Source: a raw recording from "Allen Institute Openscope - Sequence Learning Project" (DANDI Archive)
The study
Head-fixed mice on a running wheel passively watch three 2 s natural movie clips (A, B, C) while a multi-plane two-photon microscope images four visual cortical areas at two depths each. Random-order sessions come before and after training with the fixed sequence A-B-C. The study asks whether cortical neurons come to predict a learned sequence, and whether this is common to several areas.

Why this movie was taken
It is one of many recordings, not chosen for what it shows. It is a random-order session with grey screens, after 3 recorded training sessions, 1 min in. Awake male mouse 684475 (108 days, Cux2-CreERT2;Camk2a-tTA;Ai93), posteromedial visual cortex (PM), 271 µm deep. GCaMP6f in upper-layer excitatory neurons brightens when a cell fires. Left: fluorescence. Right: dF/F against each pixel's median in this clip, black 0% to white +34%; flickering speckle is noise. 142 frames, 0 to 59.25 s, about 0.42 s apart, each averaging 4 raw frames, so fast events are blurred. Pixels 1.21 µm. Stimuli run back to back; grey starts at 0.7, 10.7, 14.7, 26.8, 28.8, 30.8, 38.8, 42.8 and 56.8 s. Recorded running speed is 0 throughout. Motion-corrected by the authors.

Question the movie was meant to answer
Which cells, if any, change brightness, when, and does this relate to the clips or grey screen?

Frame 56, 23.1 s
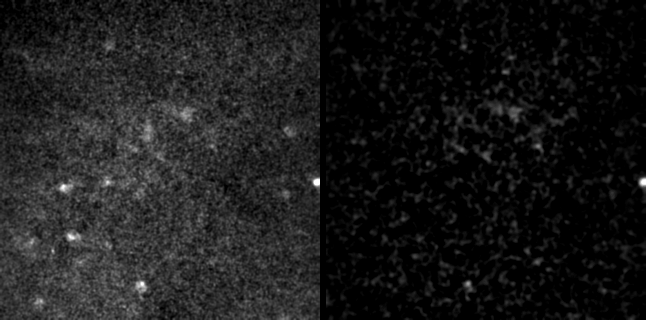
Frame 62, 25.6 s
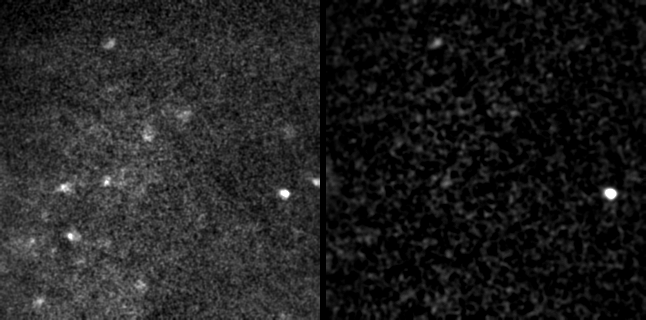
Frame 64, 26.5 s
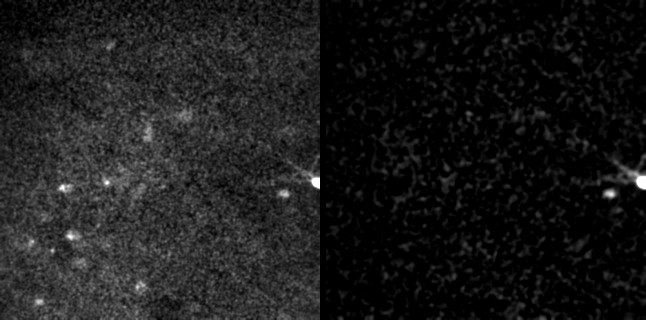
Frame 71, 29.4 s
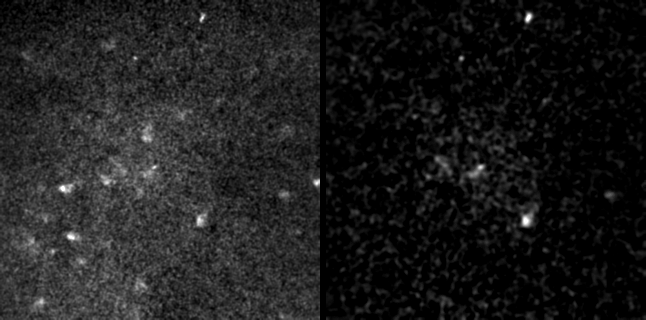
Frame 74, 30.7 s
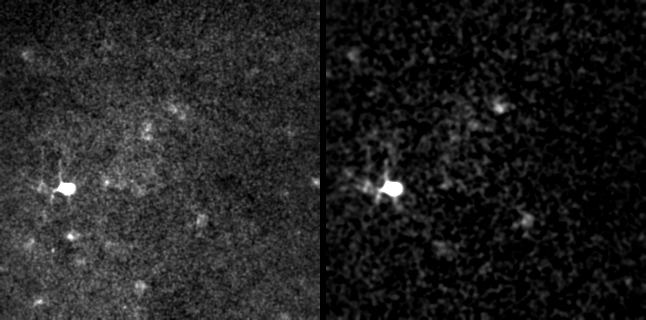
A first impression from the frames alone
The lower-edge neuron is elevated around both A-to-B transitions in the clip, the trained order. Seen: this neuron bursts far above the display ceiling at 48.7 s, in the frame straddling the A-to-B change at 48.8 s. A weak patch at the same place is already present at 18.5 s, just before the only other A-to-B change (18.8 s). My notes also record a cell near that edge at 18.9 to 19.7 s, which may be the same one. It shows no comparable signal at the end of A showings followed by something else (6.7, 10.1, 37.0 and 38.7 s frames). Against specificity, it is also weakly active at 23.1 s (C after C) and bursts again at 50.8 s (B after B). Inference: the cell could be sensitive to the learned A-to-B step, or to late A plus early B content. With two transitions, one of them weak, chance is quite possible.

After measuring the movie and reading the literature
Neuron's A-to-B firing does not hold up
One visual-cortex neuron fired around both A-to-B clip changes in this minute, but around only 3 of 12 such changes in two more recordings of what looks like the same cell, and as often late in clip B as late in clip A, so chance clustering of sparse activity, or unreliable firing to the clips, fits better than memory of the trained order.

The question is whether one layer 2/3 neuron in PM shows the trained A-to-B step when clips come in random order. The decisive tests, many A-to-B repeats and a pre-training session, cannot be run here. Those that could be run do not support it.

The activity is real. The soma at the lower edge rises at 2 of 2 A-to-B changes: z 4.3 to 7.5 at 18.5-19.8 s and a saturating burst at 48.7 s. Blank patches pass z 4 only 0.13 times per trace, and the values mostly survive changes of ROI; the 18.5 s frame is the most sensitive. Unsaturated surrounding pixels place the burst peak in the frame that straddles the change. Four of four A showings followed by something else gave no late response. The cell also fires at 23.1 s (C after C), 47.5 s (within A) and strongly at 50.85 s (B after B).

The interpretation fares worse. What looks like the same neuron can be found in two other recordings of this mouse. In the next day's random session it fires at 0 of 2 A-to-B changes and instead late in B, in a repeated A and around C. In training it fires at 3 of 10, all in the last three cycles, with the rise beginning before B. That makes 5 of 14. The 18.49 s response also precedes B; because order is random there, such a rise cannot depend on B.

Chance is a serious alternative. For this cell alone the alignment in the main movie has p=0.014; allowing for the 23 active cells watched it is 0.068, and 0.79 in training. Of onset pairs, 46% have at least one cell active at both. Another mouse had 0 of 53 cells active at both of its A-to-B changes.

A response to the end of clip A is the other candidate. A second cell in this field behaves that way, firing late in A before B, A and grey, though in only 3 of 6 showings here and 0 of 9 next day. For our neuron the training movie favours it (p=0.004 chosen window, 0.022 any phase, uncorrected). But across three movies late A and late B each succeed in 5 of 25 showings, and late-A alignment in the random sessions is p=0.29. I therefore rank it below chance.

What remains for learned order is 2 of 4 versus 0 of 11 in random sessions (p=0.057, selected after the fact). Episodic movie firing with unstable gain (PMC8397750), movie-fields in AM-PM (PMC10619982) and firing near learned transitions in V1 (PMC10849505) are in print. The record reports no such cell. Nothing new is established; cause is untested.

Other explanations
1. Late-A (early-B) visual response, unreliable, about 35%. For: training responses begin 1.3-1.6 s into A, before B, and at 18.49 s (1.76 s into A) in the main movie. A neighbouring cell (214,137) fires late in A before B, A and grey (z 22.3, 19.4, 18.3), 3 of 6 As here, 3 of 10 in training, 0 of 9 next day, so such cells exist in this field. Against: 5 of 25 overall, no more than late B; 0 of 9 next day, when its largest events are late B to early A (z 10.7), in a repeated A (9.6) and around C (6.0, 5.8).

2. True A-to-B (learned-order) selectivity, about 3%. For: 2 of 2 here; 2/4 vs 0/11 pooled. Against: 0 of 2 next day, 3 of 10 in training (5 of 14 in all), rise before B in random order, B-after-B burst.

3. B-onset response, about 5%. Against: 4 of 4 B onsets after grey or C gave nothing (z 0.5, 1.2, 0.3, 1.3), nor did B after B at 52.8 s (0.8). The 48.74 s frame straddles the change, so B could contribute.

4. Expectation of B evoked by A, about 4%. Not separable from late-A content; no pre-training session available.

5. State or running, as a modifier: training events cluster in the run at 45-57 s, but running is 0 in the main movie; correlation with population mean 0.08, -0.17, 0.12.

6. Artefact, under 1%. Averaging 4 raw frames blurs onset times but cannot create the soma-shaped, dendrite-filling burst. The roughly one-minute excerpts, however, supply only 2 A-to-B changes per random session, so the apparent 2-of-2 rule can come from the excerpting.

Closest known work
PMC8397750 (opened; nearest): V1 layer 2/3 neurons respond to natural movies in sparse episodes fixed in movie time but variable in gain across trials and weeks. Same: would fit an unreliable episode absent on another day. Differs: V1, repeated single clip, 30 trials.

PMC10849505 (opened): layer 2/3 V1, trained grating sequence ABCD. After training more cells peak at or just before element changes; activity rises when an expected element is omitted. Same: activity near a learned transition. Differs: V1, 250 ms gratings, populations, pre- and post-training tests.

PMC10619982 (opened): 97% of AM-PM broad-spiking neurons are movie-tuned, about 6 movie-fields per cell, also in immobile mice. Same: areas and movie-locked firing. Differs: electrophysiology, 30 s clip, no sequence training.

Left as new: nothing established.

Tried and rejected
My first reading, late-A response as the leading explanation, was demoted after a check (late A 5/25 equals late B 5/25; random sessions p=0.29). Drift, duplicate frames, brightness change, neuropil and ROI choice do not explain the activity. Clipping was bypassed with unsaturated surrounding pixels. Population-wide event: no correlation. Pure B-onset response: absent at other B onsets.

Could not be run: the pre-training comparison, the full session with many A-to-B repeats, and unaveraged frames. Whether the 48.74 s burst began before or after B is unresolved: frames last 0.42 s and it is not stated whether the time marks a frame's start or centre. Cell identity across movies rests on landmarks matched by eye.

